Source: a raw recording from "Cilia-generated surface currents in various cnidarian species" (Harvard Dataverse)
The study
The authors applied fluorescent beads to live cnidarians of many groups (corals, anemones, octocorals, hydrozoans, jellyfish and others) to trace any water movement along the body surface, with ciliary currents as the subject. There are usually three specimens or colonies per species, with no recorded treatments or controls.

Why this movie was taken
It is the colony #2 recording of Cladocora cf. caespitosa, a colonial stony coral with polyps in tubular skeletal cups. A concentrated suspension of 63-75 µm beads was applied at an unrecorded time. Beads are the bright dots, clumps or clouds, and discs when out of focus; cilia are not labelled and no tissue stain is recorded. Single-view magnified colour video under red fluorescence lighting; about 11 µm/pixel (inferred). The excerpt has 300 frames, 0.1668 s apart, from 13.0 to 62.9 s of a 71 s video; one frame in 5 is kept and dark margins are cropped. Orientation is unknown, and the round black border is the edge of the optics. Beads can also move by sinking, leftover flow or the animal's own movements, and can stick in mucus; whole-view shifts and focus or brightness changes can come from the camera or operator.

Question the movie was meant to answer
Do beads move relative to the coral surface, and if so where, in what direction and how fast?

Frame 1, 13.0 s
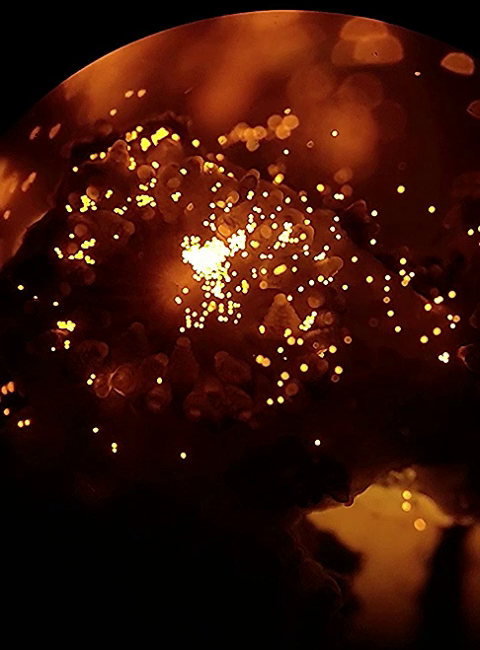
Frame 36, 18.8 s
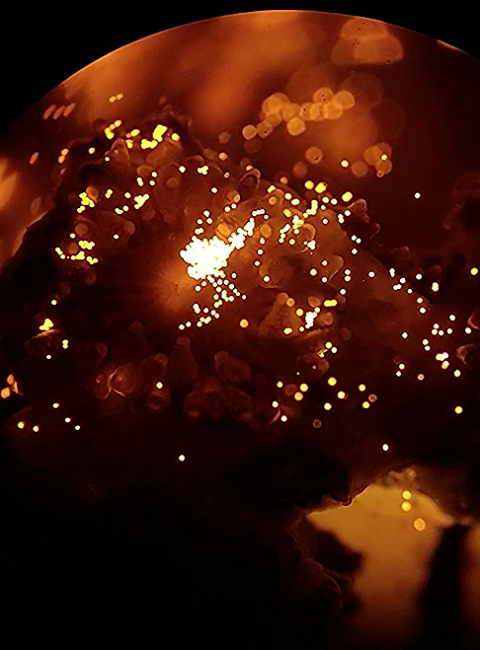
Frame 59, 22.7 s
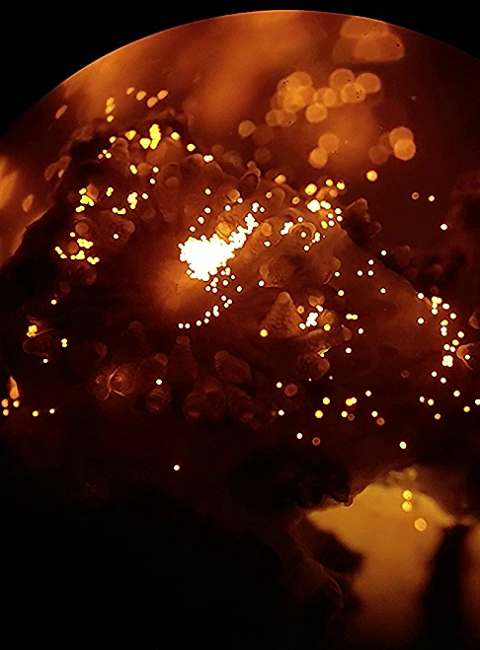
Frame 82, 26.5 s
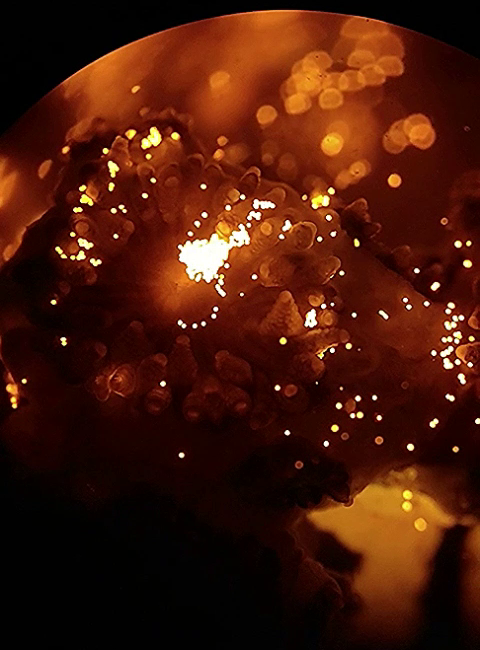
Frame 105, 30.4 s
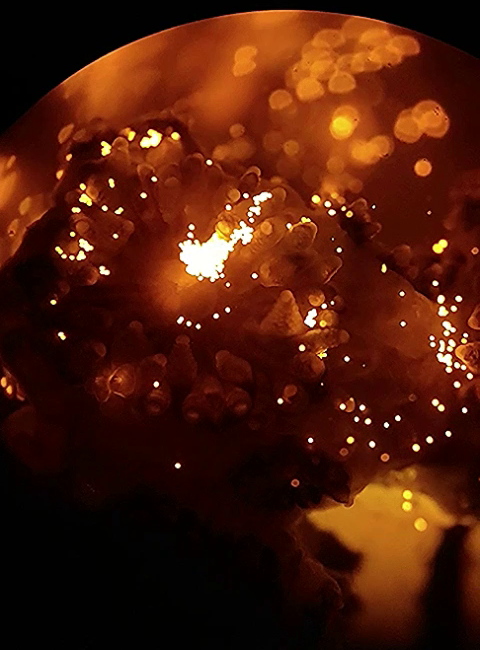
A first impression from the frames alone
The base bead's swing is sawtooth-shaped and may slow: fast away from the polyp, slow return. Seen: across the sampled frames, the bead is closest to the polyp near 13, 20, 27, 33, 40, 47, 56 and 62-63 s. Most cycles last about 6.5-7 s, but the one from about 47 to 56 s is longer. The legs are unequal: late outward moves are mostly complete within about 1.5 s (48.5-49.7 s and 57.1-58.6 s), while the return from 49.7 s takes about 6 s. The notes describe a roughly 7 s swing but not this asymmetry or the longer late cycle. Inference: a bead orbiting in a small near-wall eddy could pass quickly near a ciliated surface and slowly in the return flow, giving a sawtooth when seen nearly edge-on. Slow change in its orbit would alter the period. A mucus tether repeatedly stretched and released could also give a relaxation-like waveform. Either way, a local mechanism holds one bead in place for 50 s.

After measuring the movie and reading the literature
Bead circling in a tiny coral-side eddy
One bead beside a coral polyp repeats the same short trip for 50 seconds, quickly away from the polyp and slowly back, probably because it circles in a small eddy of the kind already known to be made by cilia on coral surfaces, although the cause was not tested.

Corals stir the water at their surface with cilia, and small vortices next to coral tissue are already described. The question was whether one bead beside the base of a Cladocora polyp repeats a fast-out, slow-back swing, and what holds it there. The decisive tests of cause (cilia arrest, a side view, finer tracers) cannot be run on this movie.

The swing is real, for this one bead. In 7 of 7 outward strokes it moves away faster than it returns. Most of each outward stroke takes 1.0-1.2 s at peak speeds of 139-174 um/s; the matching part of the return takes 2.7-3.7 s at up to 49-59 um/s. The plate is still to 0.02 px and no consecutive frames are duplicates. Slowing is only partly supported: periods run 7.0, 7.0, 6.3, 6.7, 7.5, 8.3 s, and the excerpt cuts off the seventh cycle.

The most informative result is that the two legs look different. At the same projected position the bead's bright area is smaller on the outward leg in 35 of 35 position bins over 6 of 6 complete cycles, and the image-plane loop is thin and changes sign. A loop seen nearly edge-on would do this. But depth is inferred: compression or lighting could also change a fast bead's appearance, and the control for speed is too noisy to settle it. A glow on the polyp side had seemed to place the fast leg nearer the tissue; most other moving beads trail a similar glow, so that argument is dropped.

Looping beads are not unique to this spot. One near this polyp's mouth has a period near 7 s, and one at the mouth rim of colony #1 has 4.4 s. The base-of-polyp sawtooth was found in neither of the two other movies.

The best reading, about 60%, is a local ciliary eddy. In black corals such vortices turn once in about 6 s, measure 0.28 mm in one species and run fastest next to tissue (PMC13319206); in Porites they are 200-500 um and absent with cilia arrested (PMC7200650). The main rival is lift by ciliary current followed by sinking: the authors' sinking limit, 167 um/s, is close to the fast-leg speed, though buoyancy was adjusted and the direction of gravity is unknown. A transparent mucus tether is not excluded.

The passages read of the source paper (PMC13111671) describe Cladocora currents toward the mouth but no such orbit; its figures could not be seen. What is left as new is one well-measured track of a large bead in a probable flow of a known kind.

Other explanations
1. Lift and sink: ciliary current lifts a slightly heavy bead, which then sinks back. About 23%. For: nominal bead density 1.09 g/cm3; authors' sinking bound (under 1 cm/min = 167 um/s) is close to the fast-leg peak; foot and stalk currents toward the oral disc are reported for related polyps. Against: salinity was adjusted toward near-neutral buoyancy; gravity direction unknown; speed is sharply peaked. It would still need ciliary flow.
2. Mucus tether stretched and released: about 11%. For: would hold one bead in place. Against: no strand visible in stretched crops of one cycle, which cannot exclude a transparent one; rounded turns; legs differ in appearance. Not excluded.
3. Polyp or water pulsation: about 5%. For: a mouth-side bead has a similar mean period near 7 s and its best correlation with the base bead is -0.62. Against: relative phase wanders by more than 1 rad; tissue is still; the tentacle bead does not share the rhythm.
4. Camera, stage or frame artefact: under 1%.

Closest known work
Nearest: PMC13319206 (opened in passages). Black corals; ciliary vortices about 6 s per rotation, 0.28 mm in A. wollastoni, faster next to ciliated tissue. Same: time and size scale, speed asymmetry. Differs: black corals, PIV with fine tracers, no single large bead followed for many turns.
PMC7200650 (opened in passages): Porites lutea, stationary vortices 200-500 um that were absent when cilia were arrested. Same: stony coral, size. Differs: imposed flow, 5 um tracers, no particle waveform.
PMC13111671 (opened in passages): same species, horizontal currents, no orbit described.
Shapiro et al. 2014: not opened, known only through citations in these papers.
Left as new: the periodic, asymmetric track of one 63-75 um bead beside one Cladocora polyp.

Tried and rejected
- Camera motion, drift, duplicated frames: rejected.
- Projection, averaging, excerpting: the track is frame by frame, unaveraged apart from light smoothing for speed; one frame in 5 still gives 38-50 samples per cycle, so aliasing of a slow smooth swing is not plausible. Projection can hide the depth path and distort leg speeds, so the true orbit shape and speeds are unknown. The excerpt cuts off the last cycle.
- Glow as evidence of nearness to tissue: rejected as non-specific.
- Fixed-phase drive shared with the mouth bead: not supported, but similar mean periods remain unexplained.
- Periodicity detector: first versions failed (a check no output; a check drifting tracks); the peak-counting version recovered the base bead as positive control.
- Colony #1 candidate at 135,451: set aside, dense crowd and likely identity swaps.
- Speed-only area control: no mean effect, too noisy to decide.

